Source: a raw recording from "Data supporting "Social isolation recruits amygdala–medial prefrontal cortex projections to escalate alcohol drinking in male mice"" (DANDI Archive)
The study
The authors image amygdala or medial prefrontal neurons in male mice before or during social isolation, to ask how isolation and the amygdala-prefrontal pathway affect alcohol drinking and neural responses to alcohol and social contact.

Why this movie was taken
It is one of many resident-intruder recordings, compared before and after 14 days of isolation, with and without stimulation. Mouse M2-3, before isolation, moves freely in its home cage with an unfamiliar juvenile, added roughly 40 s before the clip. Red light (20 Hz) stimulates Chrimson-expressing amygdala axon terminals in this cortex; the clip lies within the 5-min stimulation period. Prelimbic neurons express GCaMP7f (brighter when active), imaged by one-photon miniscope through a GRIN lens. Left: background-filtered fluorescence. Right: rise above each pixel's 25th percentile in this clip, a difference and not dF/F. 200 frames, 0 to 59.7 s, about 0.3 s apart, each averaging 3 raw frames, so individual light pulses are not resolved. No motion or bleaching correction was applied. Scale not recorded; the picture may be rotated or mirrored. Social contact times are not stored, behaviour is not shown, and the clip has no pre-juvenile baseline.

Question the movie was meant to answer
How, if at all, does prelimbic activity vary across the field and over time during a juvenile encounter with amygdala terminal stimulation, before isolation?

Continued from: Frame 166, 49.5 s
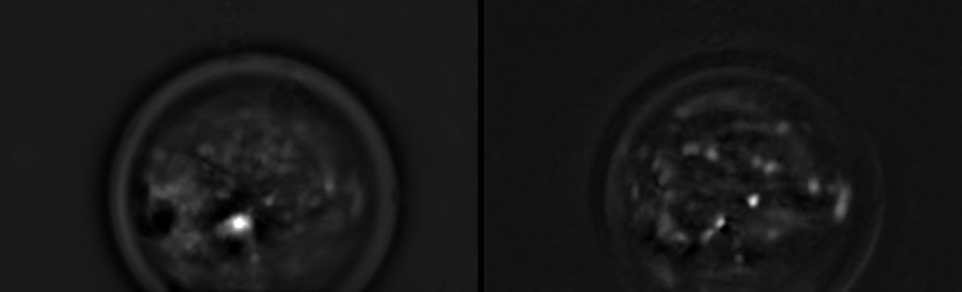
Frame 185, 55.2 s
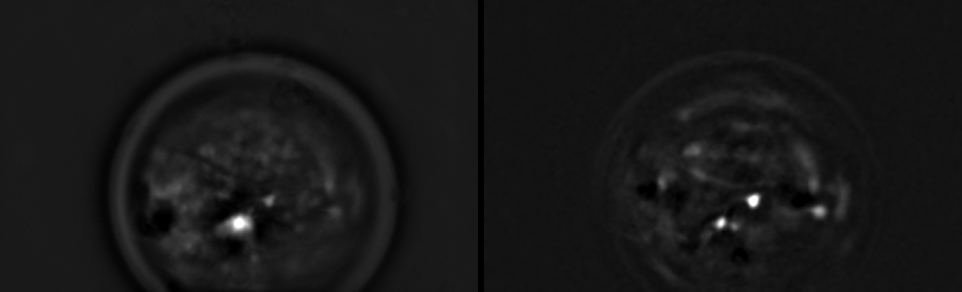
The mid-field prelimbic neuron resumes strong activity while most cells recruited around 48 s fall quiet. It dims until about 51.6 s, then grows steadily brighter to 55.2 s and stands out in the filtered view too; the rim is mostly quiet, so renewed spiking is likely. The winding-down noted at 49.5 s was therefore a lull, the second after the dip near 43 s. Beside the elongated lens-edge source, a neighbour on the lower-field side appears by 51.3 s, dips, and is clearly stronger by 54.3 to 55.2 s as that source fades, another local handover.

The cells above the row and the one beside the large upper-field spot fade over two to four seconds, while the cell farther up peaks near 51.3 s. Cells that started together near 48 s thus end separately, which fits independent bouts as well as a transient shared input under unchanged stimulation.

The brightening at the brightest body could be displacement or focus change. The dark patches mark places at their lowest levels of the clip, and are not by themselves evidence of inhibition. A thin curved line with a brighter spot at one end appears by 55.2 s while measured tissue shift is small, so a process filling with calcium is possible, though a focus change is not excluded.

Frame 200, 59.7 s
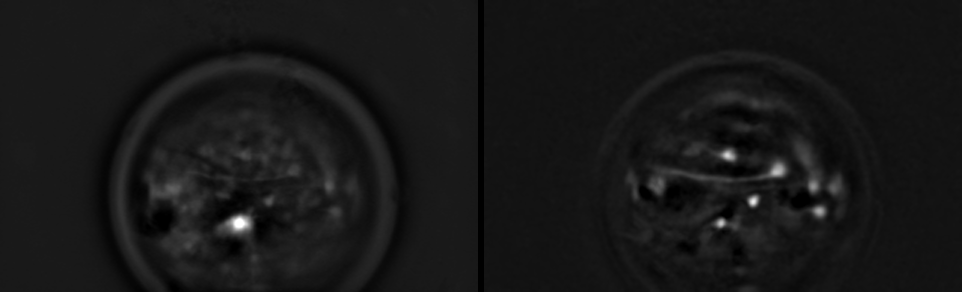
Several prelimbic neurons become active together as the mid-field neuron declines throughout the interval. Two cells above the bright row, one central and one further lensward, are faint or absent at 56.7 s, emerge by 57.6 s and brighten to the end, consistent with repeated spiking. The cluster neuron that fired near 45 s also jumps by 58.2 s and then softens, and the row's outermost lens-edge neuron rises again from 57.9 s, while the large upper-field spot fades. This is among the clip's tightest groups of onsets, but independent bouts would align this well by chance about as often as not.

A thin line about ten cell widths long brightens along its whole length from about 57 s, in step with the lensward cell, which it meets; it keeps growing after the cluster neuron at its far end has begun to fade. Measured tissue shift stays a small fraction of a cell width, so the line is most simply that neuron's dendrite filling with calcium. It follows a different path from the line at 55.2 s, by up to about half a cell width, so the two are probably separate processes. The dark bands alongside may come from the background filter, and a focus change cannot be excluded.

Across the minute, small subsets of neurons took turns rather than the whole field rising or falling. Without baseline or contact times, neither stimulation nor the juvenile can be credited.

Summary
Prelimbic pyramidal cells and interneurons both receive amygdala input in slices (PMC4804386), and 20 Hz amygdala trains activate some prefrontal units and suppress others in awake mice (PMC9803354). GCaMP7f reports the resulting calcium entry. Here, small groups of neurons took turns being active, with no field-wide rise or fall. A row of cells was active at the start and had mostly faded by 6 s. A lens-edge pair then rose, peaked near 8 s and declined, the outer cell losing half its rise only after about 11 s. From 12 to 20 s, activity spread among upper-field and cluster cells. Strong cells switched on in the upper field and at the lens edge at 24 s, below the row at 27 s and at mid-field at 32 s. The mid-field neuron lulled near 43 and 51 s and recovered each time. A cluster neuron active at the start fired again near 11, 45 and 58 s. At the end, two cells above the row were still rising. Most cells rose over one to three seconds and fell by half over about 3 to 8 s. The rises probably reflect repeated spiking; the slow falls could be tapering firing or slow calcium clearance. Local inhibition, recurrent excitation, adaptation or social input could drive the turnover.

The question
Partly. The movie shows that prelimbic activity is sparse, uneven and changing: the row leads at 0 s, the lens-edge pair at 9.3 s, an upper-field cell at 25.8 s, and the mid-field neuron with upper-field cells at 38.7 s. By 59.7 s the mid-field neuron is falling while cells above the row rise. Onsets near 48 and 57 s group together, but no more tightly than independent bouts would by chance. Sparse turnover with equally slow decays also occurs in recordings from two other mice on days without stimulation, so the pattern by itself does not mark a stimulation effect. The movie cannot say whether stimulation or the juvenile shapes it, because both are present throughout and there is no baseline or contact record. Tissue shift is small, but with display saturation it limits judgement of small changes, and dark patches are not evidence of inhibition.

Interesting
1. Some neurons re-enter the active set: the mid-field neuron shows three peaks between 32 and 60 s, the cluster neuron fires repeatedly, and the row's outermost neuron falls silent by 9 s and returns at 24 s. Recurrent excitation or repeated input could do this. The bouts are fairly certain, their cause is not. Comparing stimulation-off periods and aligning activity to scored contacts would test this. The mid-field neuron lies between the two row cells bright at the start, about one cell width from each, so it is neither of them returning.

2. Neighbours exchange activity in the cluster at 18 to 20 s and at the lens edge at 51 to 55 s. Local inhibition could do this, but chance or blurred signals could too; confidence is low. Motion-corrected source extraction, shuffled comparisons and interneuron silencing would test it.

3. A thin line brightens in step with the active cell it meets from 57 to 59.7 s, with little tissue shift, so it is more likely a dendrite lying in the imaging plane than a fold or vessel. Two-photon imaging of sparse labelling could confirm this.

